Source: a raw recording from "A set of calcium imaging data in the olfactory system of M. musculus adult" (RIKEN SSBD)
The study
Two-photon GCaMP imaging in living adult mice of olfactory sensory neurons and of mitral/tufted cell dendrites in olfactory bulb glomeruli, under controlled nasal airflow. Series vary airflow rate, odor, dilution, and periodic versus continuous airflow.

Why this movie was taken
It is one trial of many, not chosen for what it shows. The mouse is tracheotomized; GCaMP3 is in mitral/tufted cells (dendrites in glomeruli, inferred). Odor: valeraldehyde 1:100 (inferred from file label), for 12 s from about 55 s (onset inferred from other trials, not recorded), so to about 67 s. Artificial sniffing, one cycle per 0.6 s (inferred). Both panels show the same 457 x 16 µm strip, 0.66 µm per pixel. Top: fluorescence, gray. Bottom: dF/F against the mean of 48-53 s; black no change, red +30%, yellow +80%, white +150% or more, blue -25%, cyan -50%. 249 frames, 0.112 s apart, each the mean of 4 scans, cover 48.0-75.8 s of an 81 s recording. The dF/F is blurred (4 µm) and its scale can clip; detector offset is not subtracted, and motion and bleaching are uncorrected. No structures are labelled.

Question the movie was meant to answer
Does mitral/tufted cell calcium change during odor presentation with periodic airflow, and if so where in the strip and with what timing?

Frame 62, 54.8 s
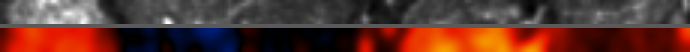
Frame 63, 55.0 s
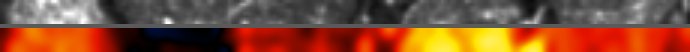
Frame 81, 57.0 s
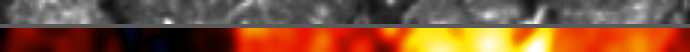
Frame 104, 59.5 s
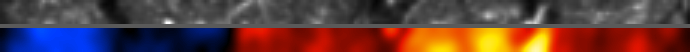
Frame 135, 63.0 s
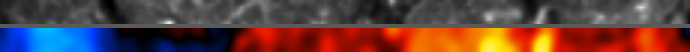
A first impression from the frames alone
One glomerulus switches from excitation to deep suppression during odor and loses its sniff rhythm, then regains both. Seen: the tuft rises to about +50% by 55.5 s, and its crests then drop by a roughly similar step each sniff, crossing baseline near 58 s. It settles near -37% with sniff modulation below 1%, against about 8% before odor, stays low about 2 s after odor probably ends, and recovers crest by crest to its pre-odor level by about 75 s. The other driven territories keep pulsing throughout. Inference: this glomerulus probably had strong airflow-driven or tonic activity, and odor removed it. Candidates are accumulating intraglomerular inhibition, lateral inhibition, or sensory neurons silenced by strong adaptation or depolarization block. Depolarization block would suit a very sensitive glomerulus that responds early and then falls silent, including to airflow. Recovery in place argues against bleaching and lasting focal drift.

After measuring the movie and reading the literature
A smell briefly excites, then silences one glomerulus
During a 12-second smell, one of six measured regions in a mouse's smell centre first lit up, then fell well below its resting level and almost stopped pulsing with the airflow, recovering only after the smell had probably ended.

Limits first: this is one tuft in one trial. Repeat trials, dilutions, sensory-axon imaging and drug block, which any mechanism needs, are not available, and the source paper could not be read.

Each glomerulus collects input from one type of sensory neuron, and many such neurons also respond to airflow (established knowledge). Here all 6 measured regions pulse at about 1.68 Hz before odor. During odor, 1 of the 6 does something different. Its fluorescence rises to +50% at 55.5 s, crosses baseline at 57.9 s and settles at -36.5%; it is half recovered at 71.4 s. Its pulse falls from 8.1% to 0.54% at 63.5-66.6 s, still just above the null, then to an undetectable 0.23%, and returns to 8.0%. The other 5 keep pulsing during odor, so airflow had not stopped. Neighboring tissue moved at most 0.25 pixel, and an imposed shift was recovered correctly. Saturation, averaging, blur and color scale do not produce this pattern.

The first reading needs narrowing. Crests fall in shrinking steps. Rhythm and mean level fall and rise together (r 0.96 and 0.99), which suggests one drive being turned down, but they are not strictly proportional: the relation is flat while excited and steeper than linear near the floor, where the sensor itself may be insensitive. Rhythm loss is also not unique: two adjoining regions, strongly excited by odor, lose theirs afterwards.

The cause is inferred. The tuft stays at its floor through 67.8 s, although driven regions are near or below baseline, and starts to recover about 1-2 s after them. That speaks against fast lateral inhibition but not against slow inhibition, and a neighbor does rise as the others fall. Failure of sensory neuron firing fits best. The nearest paper opened, PMC11633753, shows brief excitation followed by a fall below baseline in mitral/tufted glomeruli and in sensory axons, persisting there under GABA-B and D2 block, and models it as depolarization block. PMC8059884 finds calcium suppression nearly always inherited from glutamate input. Against a full match, no rebound appears by 75.8 s, another region responds before the tuft, and a small rhythm persists for part of the plateau. In PMC7198493, silencing occurred in OMP-knockout cells while heterozygous cells kept firing, so it lends little support.

The switch is therefore a new case of a known kind. What may remain new is that the odorless airflow rhythm nearly vanished and returned with it. This follows naturally if sensory neurons stop firing, and it rests on a single example.

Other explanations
1. Local inhibition of the tuft or its sensory terminals, about 23%. For: slow build-up and recovery. Against: it would have to outlast the tuft's own activity by many seconds; GABA-B/D2 block did not abolish a similar response elsewhere. Not tested here.
2. Lateral inhibition from driven glomeruli, about 12%. For: they are active throughout; slow inhibition could outlast them by 1-2 s; region B rises to +14% per sniff as they fall, which looks like release or an off response. Against: the tuft stays at -37% through 67.8 s, when C, D and E are already near or below baseline, and suppression deepens while their activity declines.
3. Focus shift, motion or bleaching, under 3%. Against: lateral shift at most 0.25 px, neighbor texture kept, recovery in place. A local axial shift of the tuft alone cannot be measured, but is unlikely with an unmoved neighbor.
The remaining 2% or so is left for other causes.
Sensor floor (not exclusive): GCaMP3 responds weakly at low calcium, so the faster-than-linear loss of rhythm near the floor may belong to the sensor.

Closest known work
Nearest: PMC11633753 (opened). Same: mitral/tufted glomeruli, GCaMP two-photon; strong odor gives a brief response and then a fall below baseline (adaptation index 1.15), also in sensory axons, modelled as depolarization block. Differs: ethyl tiglate and hexyl acetate, up to 60 s, GCaMP6f, rebound seen; the passages read report no airflow-locked rhythm in the glomerulus.
PMC8059884 (opened). Same: adapting, suppressive and biphasic responses (biphasic 26 of 748 glomerulus-odor pairs, for glutamate); calcium suppression matched by glutamate suppression. Differs: passages read do not describe loss and return of an odorless airflow rhythm.
PMC7198493 (opened). Same: sensory neurons silenced by sustained depolarization, with odor or mechanical stimuli. Differs: isolated recordings; silencing was in OMP knockouts, while heterozygous cells kept firing, which weakens it as support for this mouse.
PMC4585128 (opened). Same: habituation of glomerular responses assigned to the periphery. Differs: wide-field, GCaMP2, tests later responses; no suppression below baseline in the passages read.
PMC11908152 (opened). Same: more sensitive glomeruli respond less at high odor. Differs: explained by inhibition, and the authors say it is not rapid adaptation.
PMC3166066: abstract only.
Left as possibly new: the odorless airflow rhythm disappearing and returning with the suppression.

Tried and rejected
Sibling trial by guessed name: refused. Gray-panel dF/F exaggerates changes (tuft -55%) because of display scaling, so decoded dF/F was used; gray values serve only for crests, onset order, phase and texture. First drift table was cut from the output, so drift was re-measured with a positive control. Strict proportionality of rhythm to activity, stated in my first draft, failed and is dropped. "Rhythm abolished" is narrowed to "almost": 0.54% remains at 63.5-66.6 s.
Could processing create it? Averaging 4 scans into 0.112 s frames attenuates 1.68 Hz only slightly and equally at all times (calculation). Color scale and 4 um blur cannot produce a change limited to one tuft while others pulse; the plateau (-37%) is inside the -50% scale limit. Strip projection does not apply beyond averaging rows. The unsubtracted detector offset can only make true dF/F larger. The excerpt starts at 48 s, so earlier drift is unseen, and ends at 75.8 s, so a later rebound or D's recovery is unseen. No longer-term baseline was checked.

